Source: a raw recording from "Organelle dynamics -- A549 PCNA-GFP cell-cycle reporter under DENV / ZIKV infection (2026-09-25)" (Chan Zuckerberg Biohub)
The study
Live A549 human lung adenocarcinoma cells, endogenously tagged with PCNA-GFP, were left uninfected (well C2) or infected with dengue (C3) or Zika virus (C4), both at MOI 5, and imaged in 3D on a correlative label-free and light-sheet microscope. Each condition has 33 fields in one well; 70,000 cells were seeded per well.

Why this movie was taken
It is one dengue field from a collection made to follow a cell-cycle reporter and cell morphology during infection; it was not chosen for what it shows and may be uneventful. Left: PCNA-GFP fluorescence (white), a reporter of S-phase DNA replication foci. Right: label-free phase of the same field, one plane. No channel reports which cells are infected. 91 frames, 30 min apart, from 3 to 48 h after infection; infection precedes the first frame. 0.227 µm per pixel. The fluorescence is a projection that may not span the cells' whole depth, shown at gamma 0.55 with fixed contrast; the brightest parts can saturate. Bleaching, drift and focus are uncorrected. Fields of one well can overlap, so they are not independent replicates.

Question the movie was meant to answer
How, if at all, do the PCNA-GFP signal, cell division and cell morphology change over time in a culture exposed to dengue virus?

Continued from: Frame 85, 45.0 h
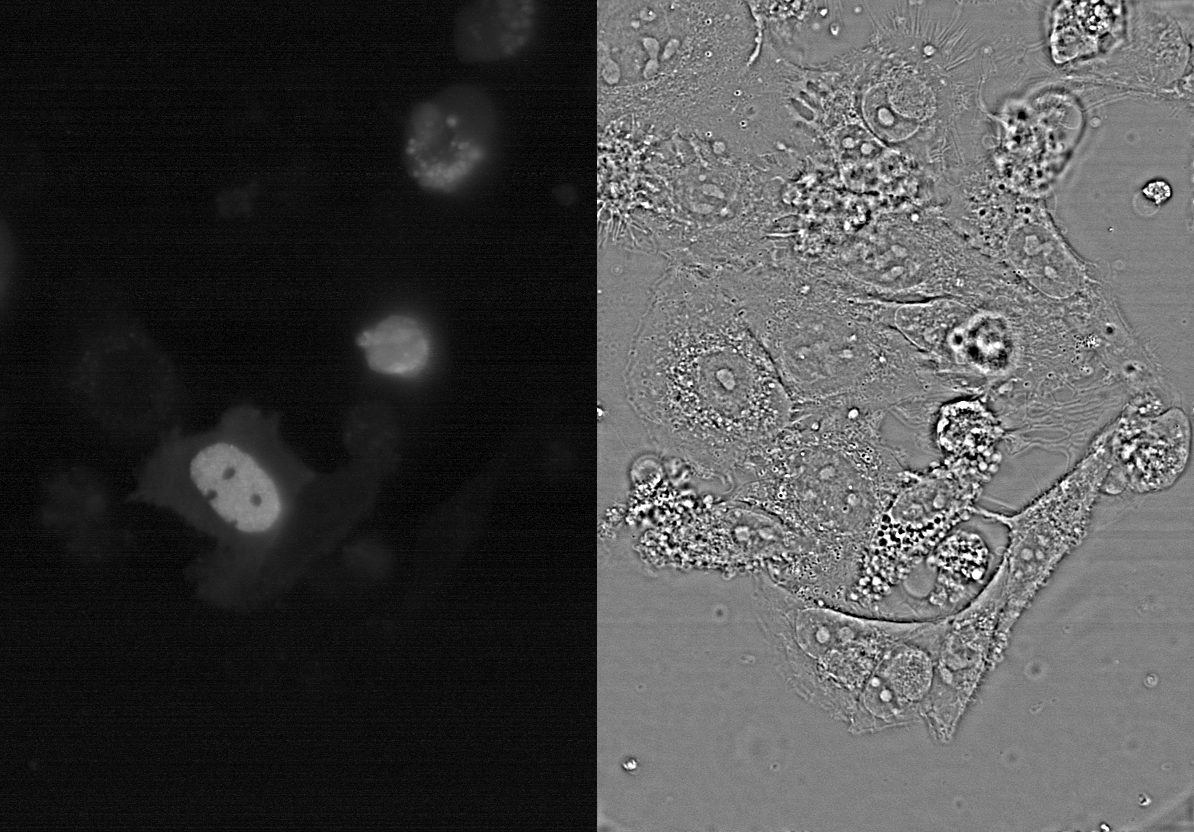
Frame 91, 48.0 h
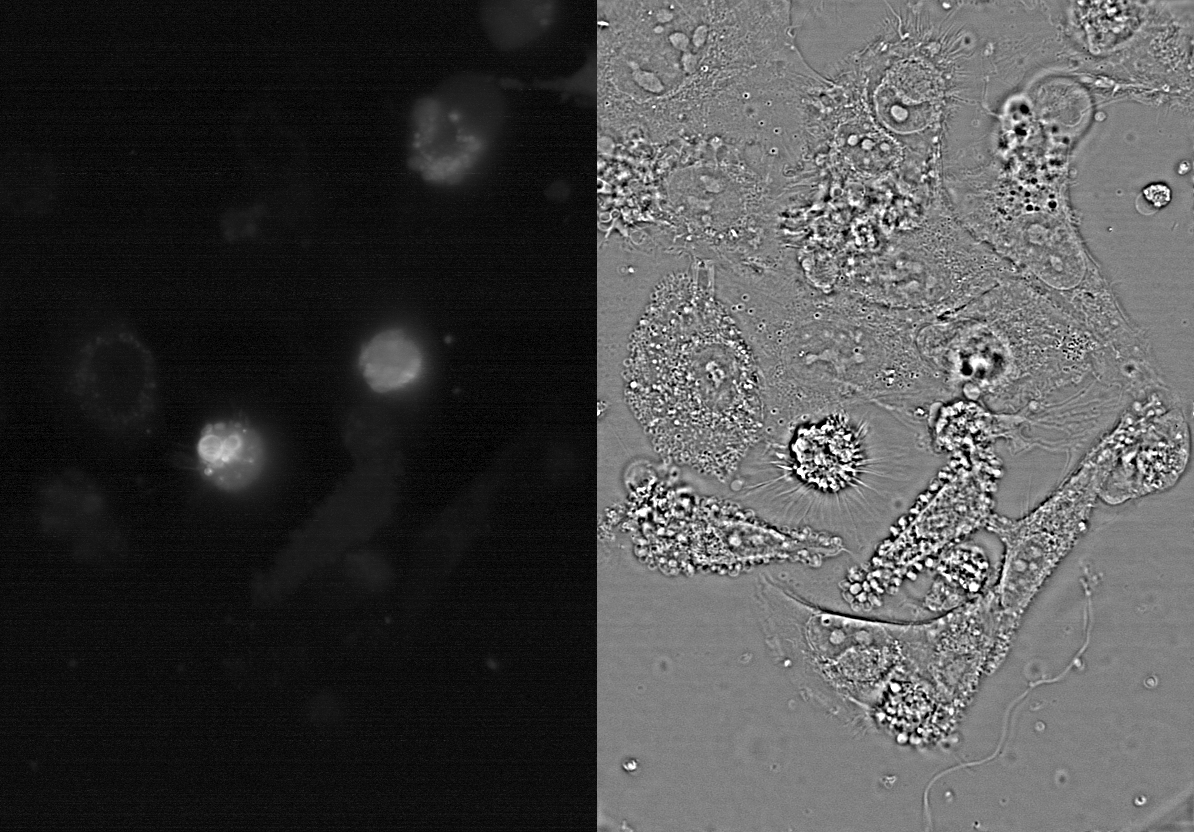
The lower older PCNA-positive cell dies, probably by apoptosis, about 21 h after S entry and without dividing. Its nucleus is intact and smooth at 45.5 h; by 46.0 h the cell has rounded onto retraction fibres, with PCNA in bright, off-centre clumps. PCNA already outlines ring-like shells at 46.5 h, perhaps around condensed chromatin or vacuoles, and larger rings are clear from 47.5 h. A PCNA-bright lobe protrudes at 46.5 h and is gone by 47.0 h, suggesting that actomyosin still drives blebbing. A failed mitotic entry remains possible.

A tip cell also collapses by 46.0 h and has not respread, so the earlier blebbing was not tolerated by every tip cell. As contacts are lost, a granular, still-nucleolated neighbour retracts into an isolated oval and more substrate is exposed.

The three PCNA-positive cells followed through S phase all died afterwards without dividing, whereas the first cell divided by 5.5 h. This fits late dengue toxicity, but imaging stress or tag effects could contribute; uninfected controls must decide.

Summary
PCNA clamps gather into foci while A549 cells copy DNA and disperse afterwards, so this reporter follows replication until the nucleus collapses. At 3 h one cell was in very late S. It divided by 5.5 h, and its visible daughter entered S by 10.5 h and lost its foci at about 19 h. Two older PCNA-positive cells waited in a long G1 or quiescence, then began S at about 21 and 24.5 h, and both lost most focal signal by about 30 h. Neighbours with little detectable PCNA rounded and respread, most obviously at 18-20.5 h; the last recognised division cleaved at about 34 h.

From 25.5 h, death increasingly replaced division. The daughter collapsed at 26.5 h, the upper older cell at 35.5 h and the lower at 46 h, each with clumped PCNA, blebbing and no successful mitosis. Apoptosis is likely, sometimes with later corpse swelling. Two upper cells filled with large vacuoles from 26-28.5 h, and one died by about 41 h. Cell loss broke the island's contacts, leaving survivors stretched or isolated around bare substrate by 48 h.

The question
The movie answers this partly. Replication foci form and resolve (10.5-19 h; 21-30 h), so S phase still starts late in the exposure. Division is clear at 5.0-5.5 h, around 18-20.5 h and at 34 h, with none recognised later. Morphology shifts from a cohesive island to vacuolation, collapse and retraction (25.5-48 h), while PCNA passes from nuclei into clumps and corpses. Three sampled uninfected fields stay largely intact and gain cells to 48 h, with only occasional blebbed bodies, whereas two other dengue fields also accumulate corpses and vacuolated cells. Surface beading occurs in uninfected cells too. The deaths and vacuoles are therefore associated with the dengue well, and imaging alone explains them poorly. Infection is unmarked, each condition is one well, and dengue fields may overlap, so causation in any cell is not shown.

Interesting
1. All three cells followed from S entry died about 14.5-21.5 h later without dividing, roughly 7, 5.5 and 16 h after losing their foci. The mother took 1-1.5 h from focus loss to mitosis, and four uninfected cells about 2-4 h. The older two also lacked the coarse late-S foci seen in those uninfected cells, so stalled replication, a G2 problem or lethal mitotic entry could explain this. The delay is well supported, its cause is not. Test with a viral-protein stain, DNA content, damage and cyclin B1 reporters, and faster imaging.

2. Large vacuoles appeared in spread cells before any collapse there and persisted for hours; none was seen in the sampled uninfected frames. Zika causes paraptosis-like vacuolation in muscle cells (PMC7508361), and dengue triggers an unfolded protein response in A549 cells (PMC2045667). Viral ER stress is a reasonable guess. An ER-lumen marker, an endosome marker and a viral stain would test it.

3. The two older cells stayed in G1 or quiescence for over 17 h, with bright cytoplasmic PCNA that faded as S approached, whereas the daughter needed only 4.5-5 h. New uninfected daughters also have bright cytoplasmic PCNA. The timing is fairly certain; shared inherited p21 or CDK2 activity is a guess. Track lineages from before infection with a CDK2 sensor.

